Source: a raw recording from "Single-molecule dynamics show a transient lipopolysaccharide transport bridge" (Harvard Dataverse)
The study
Single-molecule TIRF imaging of bacteria (inferred to be live Escherichia coli) with one subunit of the lipopolysaccharide (LPS) transport machine, LptA, B, C, D or E, dye-labelled. These proteins carry LPS from the inner to the outer membrane. Recordings were made for tracking (0.1 s per frame) or spot lifetimes (0.5-1.3 s per frame).

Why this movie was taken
It is one of several recordings of labelled LptB, the cytoplasmic ATPase of the inner-membrane complex, with an LpxC (LPS-synthesis) inhibitor, to compare with untreated controls. Subunit and treatment are inferred from file names; dye, compound, dose and treatment duration are unknown. Grey is labelled LptB; cell outlines are not shown. Only the cell side next to the coverslip is lit. Single panel, 150 frames 0.50 s apart (0 to 74.8 s), the start of a 200 s recording; no stimulus during it. Spot-rich 30.7 µm crop, 0.080 µm per pixel, smoothed, static background subtracted, fixed contrast with the brightest objects saturated; no bleach or drift correction. Spots can also vanish by bleaching, blinking or leaving the lit zone, and some may be dye on the glass. Brightness and spot counts cannot be compared between movies.

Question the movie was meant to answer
How do LptB spots behave, and how long do they last, when LPS synthesis is inhibited?

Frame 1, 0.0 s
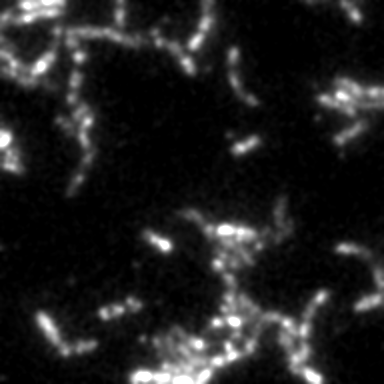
These bacteria, inferred to be E. coli, move lipopolysaccharide (LPS) from the inner membrane, where it is made, to the outer membrane. In established models, an LptB dimer sits on the cytoplasmic face beneath LptF and LptG and hydrolyses ATP. This drives LPS out of the inner membrane onto LptC, then along a periplasmic bridge of LptA to LptD/E, which inserts it into the outer leaflet. LpxC catalyses the first committed step of lipid A synthesis, so inhibiting it should starve the machine of cargo. The recording asks whether LptB then stays in fixed complexes, as expected if it is anchored through a bridge, or moves and turns over.

At the start, labelled LptB is spread along the lit face of most cells, tracing short rods about 2-3 µm long, some joined end to end in chains and others packed in clumps. Within the rods it forms closely spaced, overlapping spots on a more continuous signal, so many molecules are probably fluorescent at once and few can be resolved singly. Loading is uneven: one isolated rod is much brighter at one end, which could reflect clustered LptB, more dye, or closer contact with the glass. The rods keep their shape, so treatment has not grossly disrupted these cells, but one frame cannot separate bound from mobile LptB.

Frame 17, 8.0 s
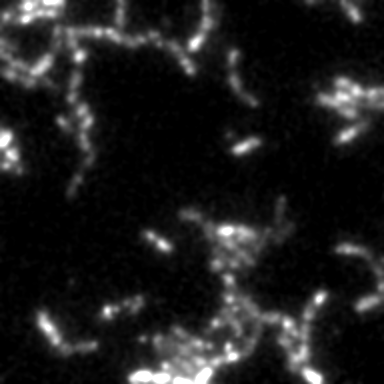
LptB is being redistributed or lost within cells that stay put. Some spots persist for the whole 8 s, including the brightest one at the top of the central clump, as expected for LptB held in a slow or fixed complex. Others are less stable. In the clump below, a very bright spot holds to about 2 s, then breaks up: its signal shifts roughly half a micrometre to a neighbouring position by 3-4 s, brightens again partway back at 5-5.5 s, and is gone by 8 s. LptB shifting a short way along the membrane would look like this, although separate molecules lighting and darkening in turn would too. A neighbour at the lower edge of the upper clump fades mostly between 2.5 and 4 s.

Gains occur too. A cell at the left edge brightens from about 5 s, and the short chain left of the lower clump goes from evenly spaced spots to one dominant end. Bleaching alone cannot add spots, so some LptB is probably moving in the inner membrane, being recruited from the cytoplasm, or recovering from a dark state. Free cytoplasmic LptB should diffuse too fast to form spots at this frame rate and may contribute to the continuous signal. Losses alone cannot distinguish complex disassembly from bleaching.

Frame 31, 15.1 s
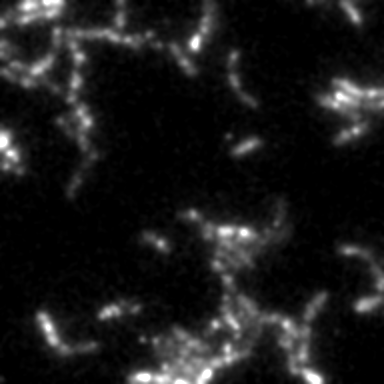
LptB continues to exchange on a scale of seconds within stationary cells, alongside more persistent assemblies. At the top of the central clump, the long-lived spot remains but loses its dominance as a neighbour about 1.6 µm away sharpens from 10.5 s and is still bright at 15.1 s. Signal was already present there at the start, so this is a site regaining LptB rather than a new one: either an inner-membrane complex capturing more LptB, or several mobile molecules converging. A spot also emerges in the cell extending from that clump by 14.1 s, too late to judge its lifetime.

Losses vary in pace. The bright end of the chain at lower right drops steeply between 9.5 and 11.5 s, returns partly at about 12 s, and then fades to a dim rod, consistent with a few molecules unbinding, moving away or bleaching in turn. The isolated rod left of the clump loses the signal at one end within about a second near 11 s, while a spot near its middle stays. Such sudden loss fits one or a few molecules better than gradual dimming of the whole cell. In the short chain left of the lower clump, the dominant end spreads into a broader row, suggesting its LptB was not firmly fixed. Without an untreated control, none of this can be attributed to LpxC inhibition.

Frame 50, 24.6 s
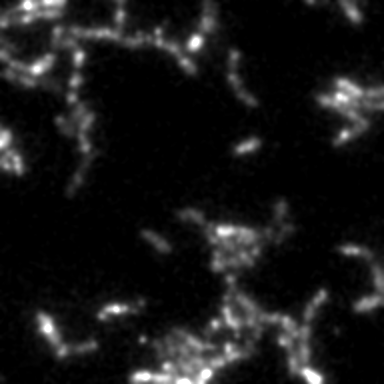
LptB is turning over at individual sites at different rates, giving some of the first spot lifetimes that can be bracketed. The spot that appeared near 14.1 s in the cell extending from the central clump is at its brightest at 17.1 s and gone by 17.6 s, about 3.5 s in all. In the isolated rod beside it, the mid-cell spot holds until 21.6 s and is lost in one step by 22.1 s, while the rod keeps an even, weak signal. So abrupt a loss suggests one molecule, or one complex, bleaching or leaving, without the whole cell leaving the lit zone.

At the top of the clump, one of the two bright spots spreads and fades mainly between 19 and 21 s, while the other persists, as does the very bright spot in the upper chain. The clump's lower corner, which already carried weaker signal, brightens at about 20 s and again near 22 s. In the short chain left of the lower clump, LptB again concentrates into one site, but about 0.7 µm from the end that dominated earlier. These gains favour continued exchange or movement, although recovery from dark states remains possible.

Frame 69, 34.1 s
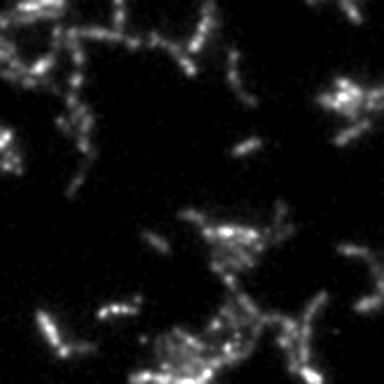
LptB keeps redistributing inside stationary cells, with brief new spots forming beside longer holds. The isolated rod next to the central clump, which had gone even after losing its spot, gains one between 29.1 and 29.6 s and loses it between 33.6 and 34.1 s, a hold of about 4.5 s. It lies roughly 0.65 µm along the rod from the spot lost earlier, so the same fixed dye switching back on is an unlikely explanation; LptB arriving at another place, or a different molecule leaving a dark state, fits better. The cell extending from the clump shows even shorter spots, a single-frame one at 25.6 s and another lasting about 1 s near 28 s. At the top of the clump, one spot persists throughout while its neighbour fluctuates, peaking near 31 s.

In the short chain left of the lower clump, the dominant site stays within about 0.1-0.2 µm of its place while a second bright spot appears about 1 µm away by 27 s, then weakens as smaller ones join the row. This suggests LptB held at one site while other molecules come and go around it, rather than one assembly splitting. The very bright spot in the upper chain, which had lasted since the start, weakens from about 33 s as its cell shows several smaller spots, so its LptB was either not permanently anchored or has begun to bleach.

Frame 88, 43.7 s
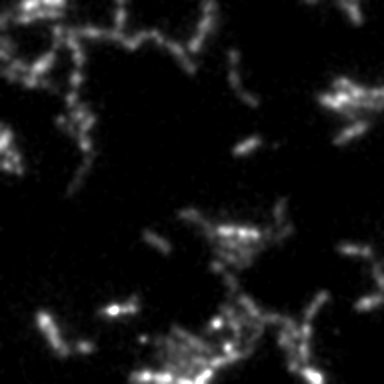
LptB shows both short-lived and persistent localisation only about 1.5 µm apart in the lower clump. A spot appears there between 35.6 and 36.1 s, stays bright through 40.7 s, drops sharply by 41.2 s and is lost by about 43.7 s, so its bright phase lasted about 5 s. Its neighbour, which becomes the brighter of the two from 42 s, and a third spot near the clump's edge last the whole interval, as expected for LptB held in slow complexes. The short one could be a complex that formed and released LptB, or one dye blinking on and then bleaching. Its sudden start and end suggest only one or a few molecules.

In the short chain left of this clump, the spot at one end almost vanishes at 35.6 s, flashes back for about half a second at 36.6 s, and then stays weaker. A site further in keeps its place, fluctuates and becomes strongest at 43.7 s. A held site gaining and losing mobile LptB would do this, while the end flash shows how brief some visits, or some blinks, can be. The isolated rod above keeps only weak, even signal and gains no new spot.

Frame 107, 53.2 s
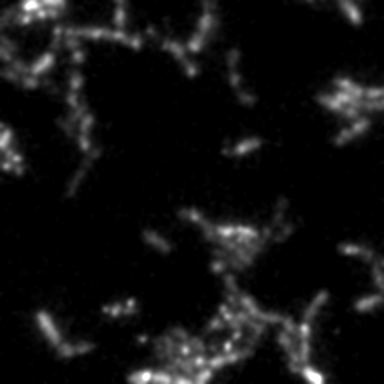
LptB that looked stably held is now being released or going dark, while one clean new hold begins. In the cell extending from the central clump, a spot appears between 47.2 and 47.7 s and is still present at 53.2 s. This cell showed only briefer spots before, so LptB there can be both briefly and more lastingly localised. In the short chain left of the lower clump, the dominant site, held at one place since about 16 s, shrinks suddenly at 45.7-46.2 s and falls again near 48 and 51.5-52.5 s. By 53.2 s it has lost more than half of its signal and leaves a row of weaker spots. Such a staged loss suggests several LptB molecules shared this site and left or bleached separately, rather than one complex departing whole.

In the lower clump, the two spots that outlasted their short-lived neighbour also weaken. One fluctuates, brightens again at 48.2 s and is much weaker by 52.7-53.2 s; the other stays bright to about 52 s and then dims. A lone spot outside the clump persists throughout, arguing against general loss of focus.

New spots form in the diffuse patch below, including one present from 51.7 to 53.2 s. One segment of the upper chain fades, mostly by 48.2 s, possibly because that cell lifted off the glass.

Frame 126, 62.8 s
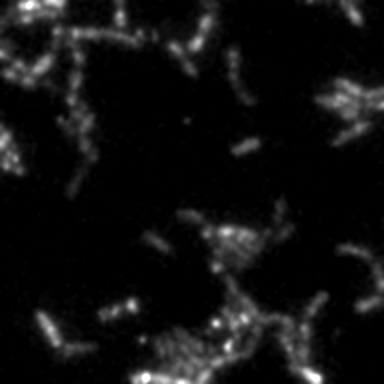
LptB is gathering into a few bright sites while others empty. In the short chain left of the lower clump, one end, which had been building, becomes dominant by 58.2 s. It is brightest at 58.7-61.7 s and then weakens partly but stays occupied at the same place, about 1.3 µm from the site that dominated before. The rest of the row, nearly dark from 58 s, brightens again at 61.7 s. LptB therefore gathers at different places within this chain in turn, as expected of mobile molecules caught at successive holding sites, though the two changes need not involve the same molecules and blinking remains possible.

In the lower clump, one spot that has stayed at one place jumps in brightness at 60.2 s, and another emerges at about 58.7 s, drops out briefly near 60.2 s and returns; both remain at 62.8 s, so their lifetimes are still open. A third lasts the whole interval. Losses elsewhere are sharp: the diffuse patch's spot is gone by 54.7 s, and the cell extending from the central clump loses its spot between 57.7 and 58.2 s. That spot began at 47.7 s, so it lasted about 10 s, a hold with both ends seen.

A faint, stationary spot also appears on cell-free glass between 57.2 and 57.7 s, probably adsorbed dye or protein, so not every new spot need be LptB joining a complex.

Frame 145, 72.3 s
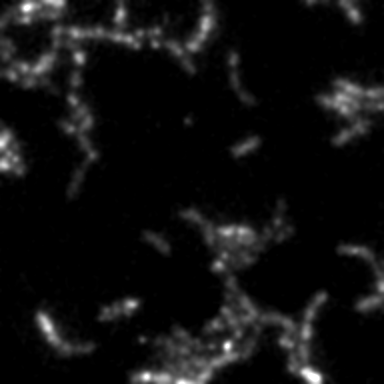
LptB is leaving or going dark at two lower-clump sites whose lifetimes were still open, while a third about 2 µm from either holds. One spot, present since about 58.7 s, weakens after 65.8 s and is lost by 69.3 s, so it lasted roughly 8-10 s. The other, bright since 60.2 s, drops sharply between 65.3 and 66.3 s, a bright phase of about 6 s, leaving the weaker signal that site had before. Between them, another spot is distinct only from 63.3 to 65.3 s, about 2 s. The persistent third spot argues against local defocus.

At the central clump's lower corner, LptB flickers at 63.8-64.3 s, dims, then jumps to full brightness between 64.8 and 65.3 s. It holds to 68.3 s and drops to a lower level by 68.8 s as a smaller spot appears beside it from 69.3 s. Steps up and down fit a few molecules arriving and leaving, or switching on and off, better than gradual accumulation; the two LptB copies in one complex could give two levels. This corner also brightened near 20 s, suggesting either renewed capture by a complex or dye recovery.

The faint spot on the glass persists, so dye can outlast many of these holds. That makes some real LptB departure plausible, although bleaching may differ inside cells.

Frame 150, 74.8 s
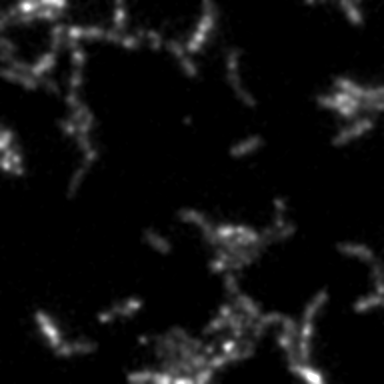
LptB continues to mix held sites with much briefer ones, and this last, finer-sampled stretch suggests some visits are very short. In the lower clump, one spot is distinct at 72.8 and 73.3 s but gone by 73.8 s, so it lasted about 0.5-1.5 s. This fits LptB briefly slowing or sampling a complex, although a chance overlap of mobile molecules or blinking could look the same. The lifetimes bracketed earlier, mostly several seconds, are therefore biased toward the longer holds.

The lower clump's brightest spot and the central clump's corner spot persist, as expected for LptB in slow complexes. In the short chain left of the lower clump, LptB gains a spot at the far end by 73.3 s that remains at 74.8 s, while the opposite end stays bright, so this is not simply a transfer between ends.

Cell positions and shapes stay stable. Whether LpxC inhibition shortens the holds requires the untreated control and a bleaching correction.

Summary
In established models, the LptB ATPase dimer beneath LptF/G drives LPS out of the inner membrane onto LptC and an LptA bridge to the outer membrane. LpxC inhibition should starve this machine of cargo; in other E. coli it led to degradation of LptA and LptD, read as disassembly of the bridge (PMC8727689). Throughout, cells stayed in place and kept their rod shape, while labelled LptB was redistributed within them. LptB formed many overlapping spots on a more continuous signal. By 74.8 s overall signal had fallen to about half, probably largely through bleaching, and what remained was slightly more punctate. Some spots were brief: in the cell extending from the central clump one lasted about 3.5 s (14.1-17.1 s), in the isolated rod one about 4.5 s (29.6-33.6 s), in the lower clump one about 5 s (36.1-40.7 s) and another only 0.5-1.5 s (72.8-73.8 s). Others held longer: one in the extending cell about 10 s (47.7-57.7 s), others for tens of seconds. In the short chain left of the lower clump, LptB concentrated in turn at three fixed places 0.7-1.3 µm apart (about 4-12, 16-52 and 55-75 s). LptB therefore probably mixes mobile molecules with temporary holding sites, although blinking could mimic some exchange.

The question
Partly answered. With LpxC inhibited, LptB still forms localised spots, some lasting under 2 s, many several seconds, and a few 10 s or more (clearest at 14.1-17.6, 29.1-34.1, 35.6-41.2, 47.2-58.2 and 72.3-73.8 s). Gains within cells show that bleaching is not the only process, but do not separate binding from movement or dark-state recovery. Compared in the same way with two untreated recordings, three treated ones gave similar apparent lifetimes (medians 1.5-2 s in both; about 11-20% of linked spots over 5 s treated, 12-15% untreated), so nothing here shows that inhibition shortens the holds. This comparison is weak: crowding creates chance links and bleaching is uncorrected. Relative to its mean, treated LptB signal fluctuated only about half as much (9-11% against 20-21% late in the recordings), so it was smoother than in untreated cells. Fewer discrete complexes could cause this, but so could denser labelling or different focus. "Treated" is inferred from the file name.

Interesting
1. LptB signal recurs at the same places. The central clump's lower corner is bright at 0-3 s, near 20 s and from 65.3 s, within about 0.2 µm. This could mean stable complexes repeatedly capture LptB, or one dye blinks; overlapping cells could also favour a spot there. The isolated rod is a counter-example: its new spot lay 0.65 µm from the lost one. Low to moderate confidence. Test: label LptB and LptF or LptC in two colours, and compare with fixed cells.

2. Some sites lose LptB in stages: the short chain's dominant site shrinks suddenly near 46 s and again near 48 and 52 s, losing more than half its signal. Each complex holds two LptB, so two steps could come from one complex, while more would need several molecules or clustered complexes. Low to moderate confidence. Test: sparse labelling, step counting and super-resolution imaging.

3. Cells differ in their LptB behaviour. The isolated rod beside the central clump loses its spots abruptly (near 11 and at 22 s) and keeps mostly even, weak signal after about 34 s, while nearby cells retain spots. It may hold more unassembled LptB, or simply have bleached. The difference is clear, its cause uncertain. Test: 0.1 s tracking per cell, with expression and growth markers, in treated and untreated cells.

